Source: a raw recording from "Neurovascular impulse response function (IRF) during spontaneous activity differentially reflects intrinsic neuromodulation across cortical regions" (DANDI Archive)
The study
The authors use widefield imaging of dorsal cortex in awake, head-fixed mice to compare spontaneous neuronal calcium, haemoglobin and release of neuromodulators, with pupil, whisking and body movement as measures of arousal.

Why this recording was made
It is one of many resting-state runs, not chosen for what it shows; no stimulus or drug is stated. Female Thy1-jRGECO1a mouse with EEG electrodes and windows over both hemispheres, anterior up (the picture may be rotated or mirrored). Left: neuronal calcium (jRGECO1a, -7.2 to +10.8% dF/F). Middle: norepinephrine (GRAB-NE, -4.3 to +3.9% dF/F). Right: total haemoglobin, i.e. blood volume (-2.0 to +2.0 uM). Each pixel is shown as change from its own clip median, so grey level is relative; black is outside the mask. Fluorescence was corrected for haemoglobin absorption, but vessel artefacts can remain; no motion or bleaching correction was added. 181 frames cover 54 s, 0.3 s apart; every second middle and right frame is interpolated. Single cells are not resolved; no spatial scale. Pupil diameter (recording median 47% of eye) is 54-64% until about 30 s, then falls to 39% by the end.

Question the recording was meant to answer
How do spontaneous calcium, norepinephrine and blood volume vary over the cortex, and does their relation depend on arousal?

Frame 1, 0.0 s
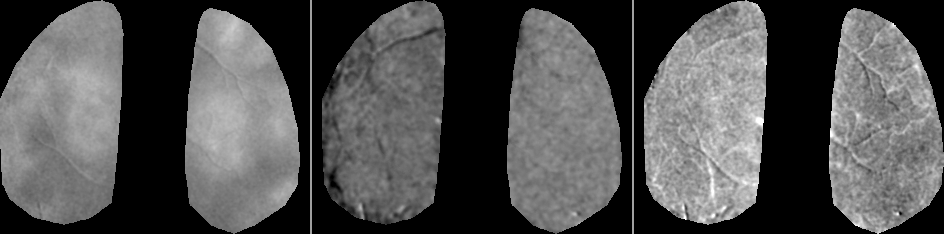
Three linked players share this awake mouse's dorsal cortex: Thy1-expressing excitatory, mostly pyramidal neurons, whose pooled calcium jRGECO1a reports; noradrenergic axons from the locus coeruleus, whose release GRAB-NE senses outside cells; and the pial and penetrating vessels, whose blood volume total haemoglobin tracks. From other work, active neurons dilate arterioles about a second later, while norepinephrine, which rises with arousal, can constrict vessels and change cortical state. With no stimulus given, the recording asks how these signals covary as arousal drifts.

The cortex starts in a fairly aroused state, with the pupil above its recording median. Neuronal calcium is moderate and patchy: broad central territories in both hemispheres are more active than the posterior cortex, a roughly bilateral pattern that would fit callosal or shared subcortical drive. Norepinephrine is more uniform and below its clip median, more clearly in the left hemisphere, so a wide pupil does not guarantee high norepinephrine at this instant. Blood volume is near its median, somewhat higher on the left, without a clear match to the calcium patches; one frame cannot reveal a lag. The paired light and dark edges along vessels probably reflect slight brain movement, so they should not be read as dilation.

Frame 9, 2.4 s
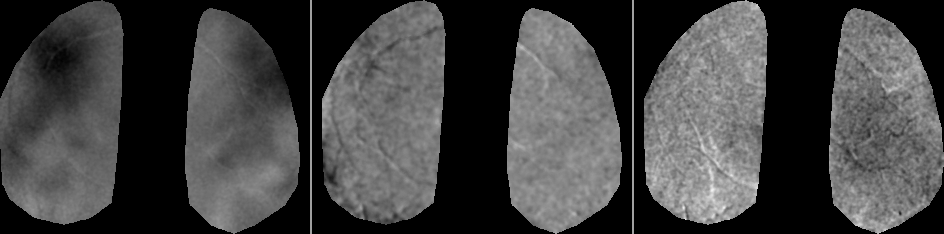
Excitatory neurons in anterior and lateral cortex abruptly reduce their activity in both hemispheres, while posterior populations stay closer to their median. Pooled calcium first rises to about 3.5% at 0.9 s and then falls broadly. By 2.1 s it has dropped along the frontal edges, while a left lateral patch is still active. That patch is also low by 2.4 s, as the deficit extends backward and sideways. Quieting within about 0.3 s fits a synchronized pause in firing, with calcium cleared as spikes stop. The bilateral, front-first pattern suggests a brief loss of shared callosal or thalamic drive, although inhibition could do the same.

Blood volume rises across both hemispheres by 1.8 s, to nearly 1 uM above median, and is back near median by 2.4 s. Calcium is falling when the vessels fill, so local coupling explains this poorly; a pressure change, movement or brief relaxation of tone is likelier. The norepinephrine signal swings the opposite way: it climbs until 1.2 s, drops by about 2% at 1.8 s and mostly recovers by 2.4 s. Neither signal shows a frontal hole to match the pause. With the pupil still wide, the pause looks regional rather than a drop in arousal.

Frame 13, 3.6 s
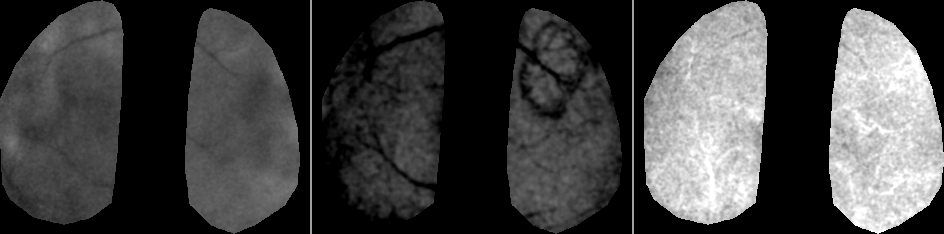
The excitatory neurons' pause spreads instead of ending, so a regional trough becomes a hemisphere-wide low. The calcium deficit leaves the frontal edge, sits laterally in both hemispheres at 2.7 s and then extends backward. By 3.3 s about three quarters of left cortex and a quarter of right cortex lie well below median. Activity is low but more uniform at 3.6 s, when earlier brighter areas have dimmed too. Local circuits are probably losing drive in sequence from front to back, more completely on the left.

Blood volume falls at first, most sharply along a branching vessel tree on the right, then rises across both hemispheres between 3.0 and 3.6 s. Over the same step, the norepinephrine signal climbs to a peak and then falls by about 3.7%. A true fall in norepinephrine could relax vessels, but this drop is nearly simultaneous and deepest along vessels. In brain slices GRAB-NE takes many seconds to decay after a norepinephrine puff (PMC10272411), so sensor unbinding probably cannot follow it. Residual haemoglobin absorption or movement therefore probably contributes substantially. The volume rise comes while calcium is lowest, so local neuronal activity is unlikely to be its main driver; a body-wide pressure or movement change is possible.

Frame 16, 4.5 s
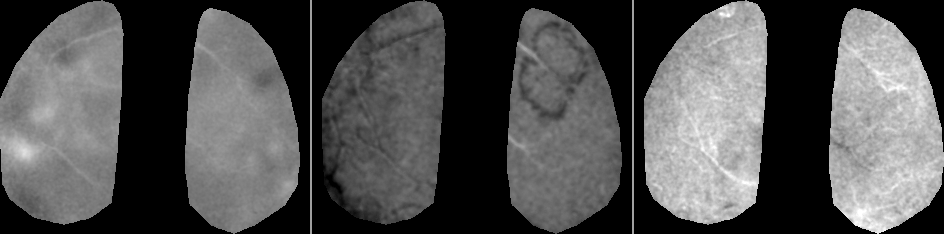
Excitatory neurons now rebound across both hemispheres, and a strong local burst builds in left posterolateral cortex. Lateral cortex on both sides is still low at 3.9 s while medial territory on the left recovers first. By 4.2 s calcium has risen broadly. The left patch intensifies to about 7% at 4.5 s, when a second focus appears anteromedial to it. The right hemisphere shows no equal partner, so local recurrent excitation or one-sided input, perhaps sensory, is more likely than purely shared drive. Small quiet spots persist anterolaterally at roughly mirrored positions.

The norepinephrine signal climbs part of the way back by 4.2 s as its dark vessel pattern fades. Blood volume is still rising slightly at that point and only then begins to ease, so simple inverse haemoglobin contamination does not explain this recovery; returning norepinephrine or the end of a movement could. The signal stays well below its median. Blood volume was already high before the burst, and no focal increase has followed at the active patch yet.

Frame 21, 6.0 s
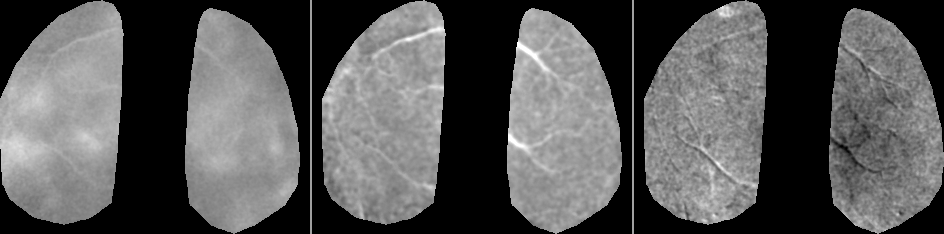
Excitatory neurons let the left posterolateral burst subside and then enter a second, broader rise. The first focus weakens by 4.8 s but stays above its surroundings, and the posterior edge of left cortex briefly quiets at 5.4 s. Lateral and posteromedial foci then strengthen together on the left at 5.7 to 6.0 s, the first focus reaching a higher level than before. Weaker posterior and lateral patches on the right suggest some shared drive, so the one-sided input I favoured at 4.5 s now looks less complete as an explanation.

Blood volume falls in both hemispheres, earliest and deepest around a medial vessel tree on the right. No lasting focal increase appears at the left patch 1.5 s after its burst, so any local hyperaemia is absent or masked by this wider decline. The norepinephrine signal climbs above its median, including between vessels. Real release could be constricting vessels, but the right-sided volume fall is already clear at 4.8 s, before most of that climb. The signal is also strongest along vessels, so residual haemoglobin absorption probably exaggerates it.

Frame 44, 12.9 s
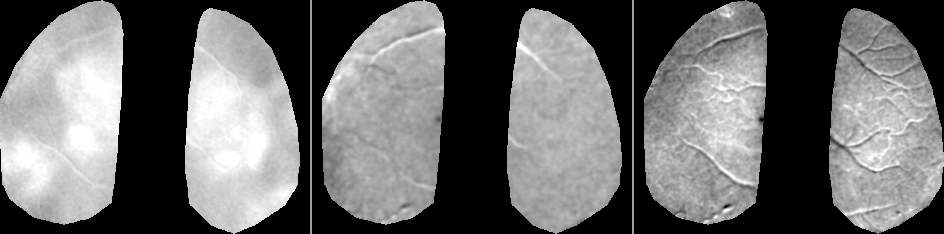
Excitatory neurons fire in strong bilateral surges, and the vessels respond with the first convincing local hyperaemia. A first surge fills medial and central cortex on both sides at 6.6-6.9 s with only a small volume increase. Calcium falls back to a moderate level by 8.4 s, then climbs to a much larger bilateral peak, above 10% in left medial and right central cortex, at about 10.2 s. It drops to roughly half by 11.1-11.4 s, surges again from 11.7 s and is again near 10% at 12.9 s, with left posterolateral and right central foci.

Blood volume is still low at 9.6 s. It rises over left medial and right central cortex by 10.8 s and is greatest there, and along tortuous right-sided branches, at about 11.4 s. This match in place, with a lag of roughly 1 s, fits neurovascular coupling, and the branches are probably dilating arterioles; the medial tree that stays dark is probably venous. The later surge does not raise volume further: it is already easing by 12.6-12.9 s, as if the response were saturating or opposed.

The norepinephrine signal rises with the surge, including between vessels, and remains high to 10.8 s as blood volume recovers, which suggests some real release. It falls by 11.4 s as vessels fill; its dark left branches then probably reflect haemoglobin absorption.

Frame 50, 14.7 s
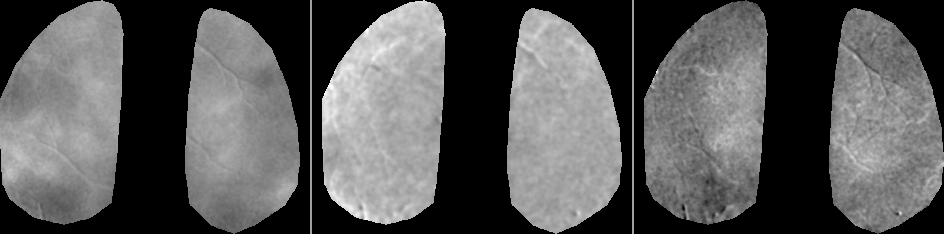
Excitatory neurons end the bilateral surge, while blood volume outlasts them. The right central population peaks at 13.2 s, then loses calcium steadily to a modest level by 14.4 s; left medial cortex quiets over a similar period. A small right posterolateral group stays active longer, and left posterolateral cortex partly recovers by 14.7 s as the posterior edge goes quiet. Shared drive is probably withdrawing, with local circuits stopping at different times.

Blood volume drains first from lateral and posterior cortex but lingers in left medial and right central territory, where calcium had been strong. This delayed, regional decline supports neurovascular coupling. The right medial tree I called venous because it stayed dark shows lighter stretches from 13.8 s, so that identification is insecure.

The norepinephrine signal rises mainly in the left hemisphere between 13.8 and 14.4 s, while the right changes little. Blood volume falls by a similar amount on both sides over that step, so haemoglobin absorption alone explains the one-sided rise poorly. Some uneven release, or a correction that works less well on the left, remains possible.

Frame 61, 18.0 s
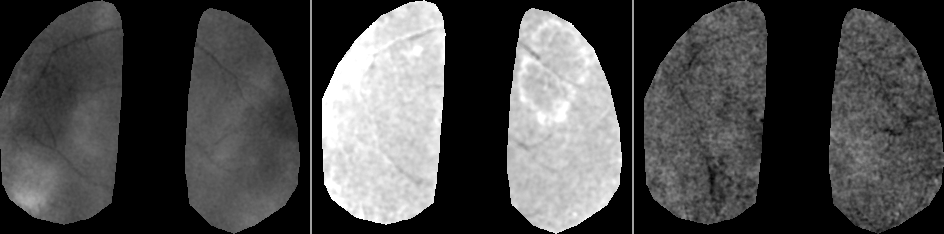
Excitatory neurons slide into a broad calcium low in both hemispheres, broken mainly by brief local bursts on the left. Paired posterior foci at 15.3 s give way to an anterior-lateral focus, clearest at 16.2 s. A lateral group ignites at 16.8 s, spreads by 17.4 s beside deepening quiet areas, and has shut off by 18.0 s, leaving a posterior focus active. This probably reflects weakened shared drive with local recurrent excitation; inhibition may confine the bursts, but is not measured.

Norepinephrine signal rises by 16.8 s, falls at 17.4 s, then jumps across both hemispheres at 18.0 s as blood volume drops. Release during this wide-pupil period could promote constriction, but the simultaneous change and dark vessels also allow haemoglobin contamination. Simple inverse contamination fits 17.4 s poorly, since both signals fall then. The sudden sharp rims in right anterior cortex look more optical than like diffusing transmitter. No focal hyperaemia has followed the lateral burst yet.

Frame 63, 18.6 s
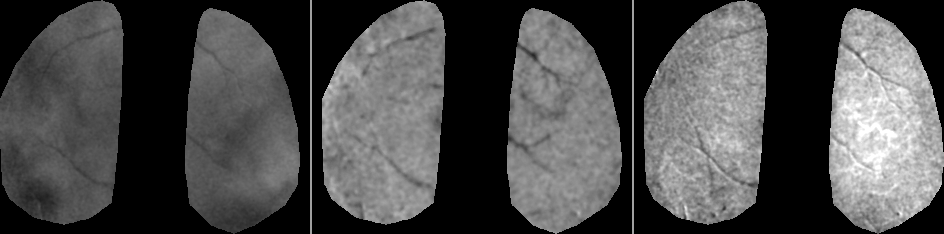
Blood vessels refill abruptly in both hemispheres, most strongly in right central cortex, where the tortuous branches change from volume-poor at 18.0 s to volume-rich at 18.6 s. These are probably the same branches that filled at 11.7 s, which supports calling them arterioles. This time no strong local calcium surge precedes them, and the recent lateral burst was on the left. Neurovascular coupling therefore explains the refill poorly; a blood-pressure or movement-related change, as at 3.6 s, is more likely. Paired edges along the larger vessels suggest some movement too.

Excitatory neurons stay mostly in their low state. The left posterior focus stops by 18.3 s, leaving a deep local deficit; brief anterior foci on both sides fade by 18.6 s, while right posterolateral cortex stays modestly active.

The norepinephrine signal falls as volume rises. The right anterior rims turn from bright to dark in place, but the blood-volume map shows no matching rims, so they are probably a fixed local difference in the window or sensor that exaggerates whatever the signal does, rather than filling vessels. They cannot by themselves separate a loss of norepinephrine from haemoglobin absorption. The middle time point is interpolated, so it cannot order the two changes.

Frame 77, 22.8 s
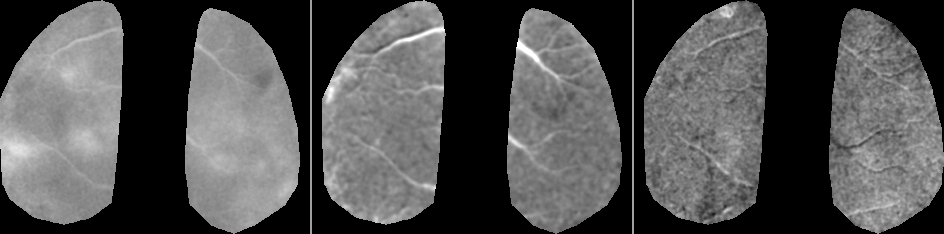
Excitatory neurons leave their calcium low and return to broad bilateral activity. Deep deficits spread through left lateral and right anterolateral cortex at 19.2 s, broken by a brief left lateral burst at 19.8 s that lasts about 0.3 s. Lateral populations on both sides reactivate by 20.7 s, most strongly on the right, and calcium is raised across both hemispheres by 21.3 s. This order suggests returning shared drive recruiting lateral circuits first. A left medial focus then persists, joined by anterior and strong posterolateral foci at 22.8 s.

Blood volume is low on the left at 19.8-20.4 s, is rising on both sides by 21.0 s and is high at 21.6-22.2 s, then collapses at 22.8 s while calcium is still rising. Because volume was recovering before the broad calcium rise, local coupling explains at most part of this; the collapse probably reflects constriction, a pressure change or movement.

The norepinephrine signal brightens mainly along large vessels at 22.8 s, with little change between them, as volume drops. Residual haemoglobin absorption or movement explains this better than widespread release.

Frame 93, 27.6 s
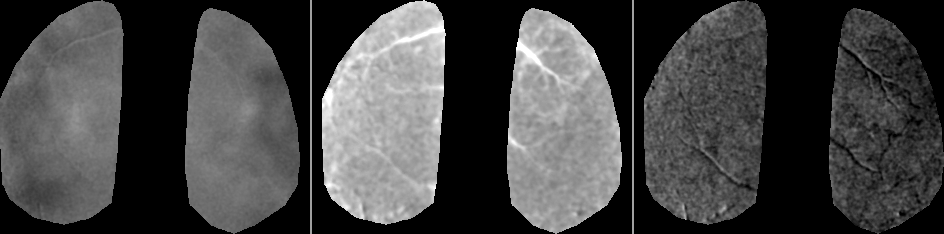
Norepinephrine rises over tissue in both hemispheres, just after a neuronal surge and during the reported peak of body movement (24-26 s), which fits a brief arousal-related release. The GRAB-NE signal climbs from near median at 24.0 s to 1-2% above it at 25.8 s, most on the left, with little of its earlier vessel pattern. Blood volume dips slightly at first and then recovers as norepinephrine peaks, so inverse haemoglobin contamination explains that peak poorly. The signal has eased by 27.0 s. Blood volume then drops sharply at 27.6 s, when the tortuous right branches, probably arterioles, become volume-poor. Norepinephrine rises again in that same step, with bright vessels returning, so this collapse cannot be read as a simple delayed result of the first rise; noradrenergic constriction, pressure and movement all remain possible, and contamination probably adds to the second rise.

Excitatory neurons dip at 23.7 s, surge bilaterally at 24.3 s, then quiet by 25.2 s except for local foci. Right central neurons stay active until 26.7 s before most activity subsides. Right central blood volume rises modestly from 25.2 s and is highest at 25.8-26.4 s, about 1-2 s after the surge: weak, one-sided coupling, perhaps opposed by norepinephrine. Falling neuronal activity may also favour the final volume loss.

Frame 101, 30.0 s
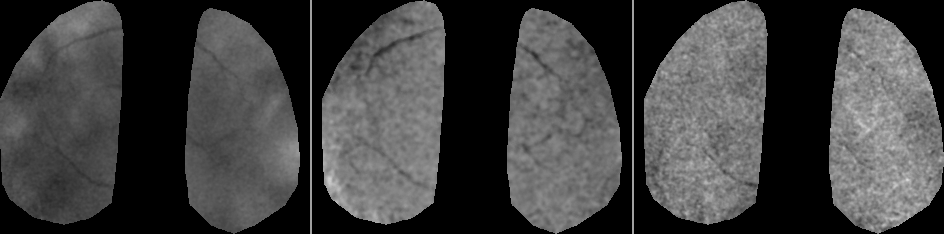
The vessels refill, empty again and refill within about two seconds, and the norepinephrine signal does not simply mirror them. Blood volume recovers by 28.2 s while the GRAB-NE signal is still as high as at 27.6 s, so this first refill cannot come from falling norepinephrine, nor does absorption show its expected inverse change. The signal then drops by about 1.7% at 28.8 s with blood volume almost unchanged, which suggests a real fall or an optical change unrelated to volume. At 29.4 s both reverse: volume drops in both hemispheres as norepinephrine rebounds, and at 30.0 s volume returns as norepinephrine falls. That second swing fits either noradrenergic tone or haemoglobin absorption, and the speed argues against slow transmitter clearance alone.

Excitatory neurons stay mostly quiet, apart from brief local bursts. A left anterolateral group fires at 28.8 s and both hemispheres burst in roughly mirrored anterolateral cortex at 29.1 s, fitting callosal or shared drive; both are off by 29.4 s. The refill at 30.0 s is clearest in right central branches, where calcium had been low, so local coupling explains it poorly.

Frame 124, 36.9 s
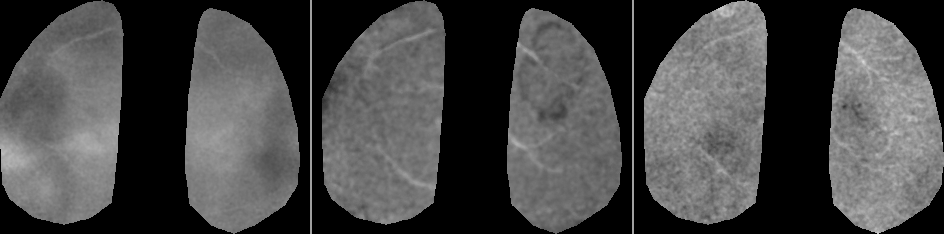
The excitatory neurons pass through two deep calcium troughs and then recover as the pupil is reported to narrow. Lateral groups fire on the right at 31.2 s and the left at 31.5 s before both hemispheres, including anterior cortex, fall deeply at 32.1 s. Left cortex partly recovers at 32.7-33.3 s. A second trough opens anteriorly on both sides at 33.6 s and covers most of both hemispheres by 33.9-34.2 s, spreading backward on the left. Short bursts cut through it: left posterolateral at 33.6 s, right lateral at 33.9 s and left lateral at 34.2 s. Shared drive probably lapses twice while local circuits still ignite. Calcium is broadly raised by 36.9 s.

Blood volume is low from 31.8 to 32.4 s, with paired vessel edges suggesting some movement. Right anterior cortex refills first, at 33.6-34.2 s, about 1 s after a modest calcium rise there that the left lacked, so local coupling is plausible for that patch. It cannot explain the bilateral refill at 35.4-36.0 s, which fills the probable arterioles while neurons are still low.

The norepinephrine signal falls to its lowest at 35.4 s, more on the left although blood volume is no higher there. Some real decline, relaxing vessels, is plausible, with absorption adding to it. By 36.9 s both changes partly reverse.

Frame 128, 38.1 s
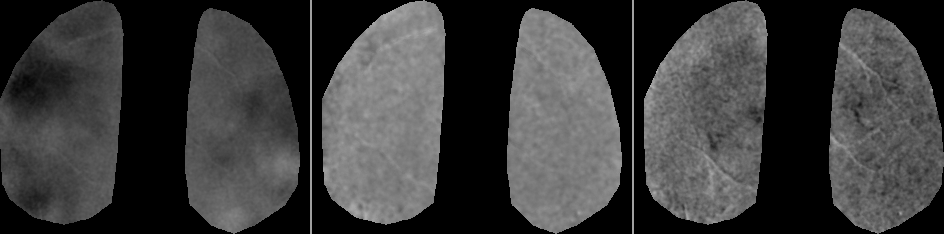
Excitatory neurons lose the recovery seen at 36.9 s within about a second, and the new calcium trough grows from left anterolateral cortex, the territory that had recovered least. Brief bursts light anterior-to-anterolateral cortex on both sides at 37.2 s. Calcium then falls widely, and by 38.1 s the left deficit is deep and has spread medially and backward, with a weaker counterpart in right lateral cortex. A right posterolateral group stays modestly active. Shared drive has probably lapsed, with left local circuits falling silent most completely; active inhibition could look the same.

The norepinephrine signal climbs evenly over both hemispheres between 37.2 and 37.8 s, by roughly 0.5-1%, losing its vessel pattern. Blood volume hardly changes over that step, having already fallen on both sides by 37.2 s, so haemoglobin absorption explains the climb poorly. A brief real release is plausible despite the reported pupil narrowing. Blood volume then turns down again on both sides by 38.1 s, as noradrenergic constriction could produce, although the neuronal trough begins at the same time and that last volume point is interpolated.

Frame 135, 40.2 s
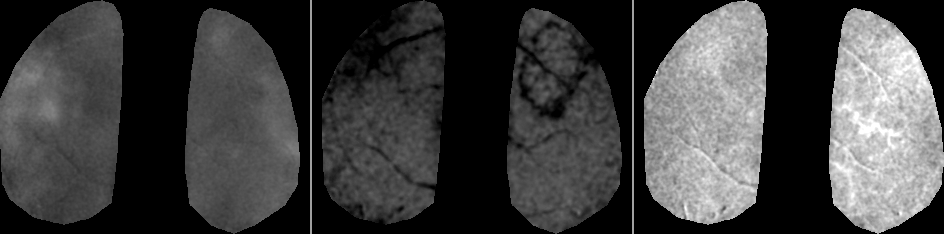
The vessels empty and then refill in both hemispheres within about two seconds, while the norepinephrine signal swings the opposite way. Blood volume is lowest at 39.0 s, especially in right central cortex, at about 1.7 uM below median. By 39.6 s the probable arterioles there are filling, and by 40.2 s both hemispheres are volume-rich. The refill comes while neurons are at their quietest, so relaxation of constricted vessels, a pressure change or movement is more likely than local coupling.

The norepinephrine signal peaks at 39.0 s, is back at its median by 39.6 s together with volume, and falls to its lowest in this interval by 40.2 s. Such exact mirroring suits haemoglobin absorption or movement. Yet the peak is stronger on the left while volume loss is deeper on the right, so some real release and decline are plausible.

Excitatory neurons sink into a deep bilateral trough at 38.7 s, apart from small anterolateral bursts. They ease only briefly at 39.0 s and fall again, so that nearly all of both hemispheres is low at 39.6 s. Vessels show through the calcium signal then, so part of that even dimming may be optical. Activity partly returns by 40.2 s, led by left lateral cortex; shared drive is probably returning unevenly.

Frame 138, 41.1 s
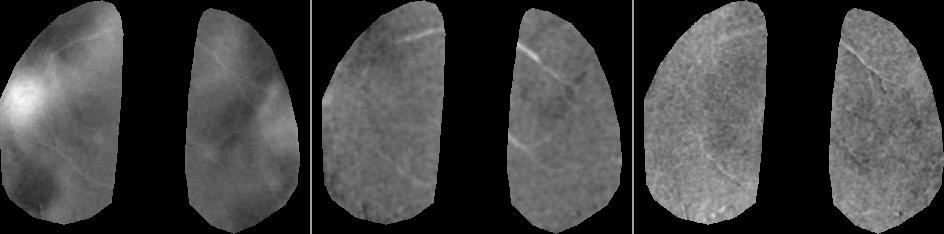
The excitatory neurons fire a strong burst in left lateral cortex after a false start. The left lateral activity that I read at 40.2 s as returning drive instead fades by 40.8 s, when patches of low calcium lie across both hemispheres. Within the next 0.3 s the burst ignites to about 9%, with a weaker partner in right lateral cortex and a deep deficit in left posterolateral cortex. The rough mirror pairing fits callosal or shared subcortical drive, probably amplified locally on the left. Inhibition may limit its spread, but is not measured.

The vessels begin to lose volume before the burst, but only slightly by 40.8 s, and the larger loss is seen at 41.1 s. That last point is interpolated, so it cannot be timed against the burst; local hyperaemia, if any, is still to come. The norepinephrine signal has already recovered about half of its deficit by 40.8 s, with little change in blood volume, so haemoglobin absorption explains that part poorly. Returning norepinephrine or the end of a movement could contribute. The bright large vessels at 41.1 s, by contrast, match the volume loss and probably are absorption.

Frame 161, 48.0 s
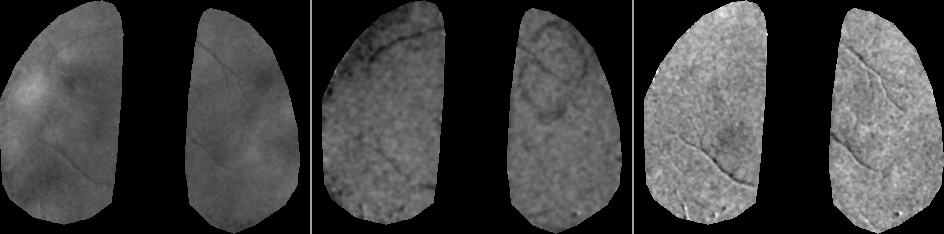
Excitatory neurons shut off the left lateral burst within about 0.3 s and settle into low, patchy activity. Calcium in the burst territory is close to median by 41.4 s and far below it by 41.7 s, while posterior cortex on the left fires briefly at 41.7-42.0 s. A deep anterolateral deficit follows at 43.5 s while right posterolateral neurons stay active, and the left lateral group fires again, weakly, by 48.0 s. Spent local excitation or inhibition could produce this alternation.

Blood volume in the burst territory rises by about 0.5 uM relative to the rest of its hemisphere, most by 42.0 s, a lag near 1 s that fits modest local hyperaemia hidden inside a bilateral swing. Posterior volume on the left is highest at 42.6 s, after the posterior activity. Both hemispheres then empty at 43.8 s, refill by 46.2 s, dip at 47.4 s and refill again by 48.0 s without a preceding calcium surge.

The norepinephrine signal fluctuates around or below its median, with brief drops at 42.6, 45.0 and 48.0 s when volume is raised. The mirror fails at 43.8 s, when volume is lowest but norepinephrine is unchanged on the left and slightly lower on the right, and at 46.8 s, when both fall. Absorption alone is therefore insufficient, but no sustained release is visible as the pupil narrows.

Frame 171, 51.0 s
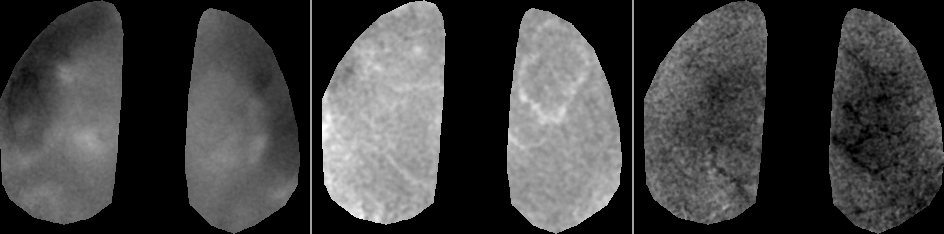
The vessels lose blood volume in both hemispheres, and this loss follows a brief bilateral neuronal surge instead of the hyperaemia that local coupling would predict. A left anterior group bursts at 48.3 s, then calcium rises mainly in medial and posterior cortex on both sides at 48.9-49.2 s and has partly faded by 49.5 s. Blood volume is steady until 49.2 s and then falls through 51.0 s, most in right central cortex, where the probable arterioles become volume-poor. Something evidently overrode coupling here: a pressure fall, movement or constriction are candidates.

The norepinephrine signal stays about 1% below its median until 49.8 s and only then jumps above it at 50.4 s, reaching its highest at 51.0 s in left lateral cortex. Volume is already falling at 49.8 s, so noradrenergic constriction could deepen the loss but probably did not start it. Volume loss is deeper on the right, so some real release on the left is plausible despite the reported narrow pupil, with haemoglobin absorption adding to it.

Excitatory neurons pause across frontal cortex on both sides at 50.1 s, partly recover by 50.4 s, then fall quiet anterolaterally while medial left neurons fire. Shared drive probably lapses, but the volume loss began before this pause.

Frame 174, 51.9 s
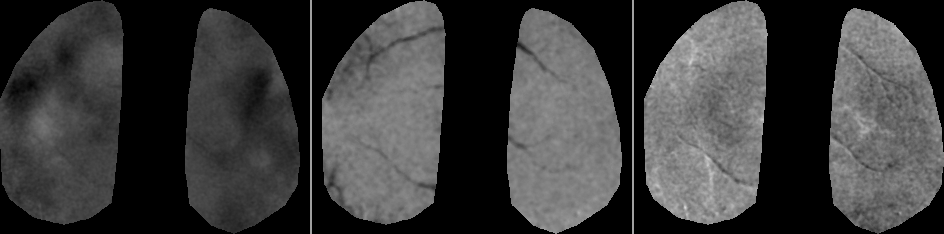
The vessels begin to refill in both hemispheres as excitatory neurons fall broadly quiet. By 51.6 s blood volume is back near median on the left, with a posterior branch filled, but the right is still below median. The probable arterioles in right central cortex lose their volume-poor look and start to lighten by 51.9 s; central cortex on both sides fills last, including the left medial territory active at 51.0 s. Local coupling therefore fits poorly; relaxing constriction, a pressure change or movement is more likely.

The norepinephrine signal falls, as real decline or haemoglobin absorption would produce. The large posteromedial vessels, however, go dark in both the norepinephrine and blood-volume signals, with paired edges, so movement probably contributes too.

Excitatory activity drops within 0.3 s at 51.3 s to about 4% below median on the left, deepest in anterolateral cortex, but faint vessels also appear in the calcium signal, so part of the general dimming may be optical. The neural pattern still changes: a weak left posterolateral focus at 51.3 s ends quickly, and by 51.9 s a left lateral group is slightly active beside roughly mirrored anterolateral deficits, suggesting uneven return of drive.

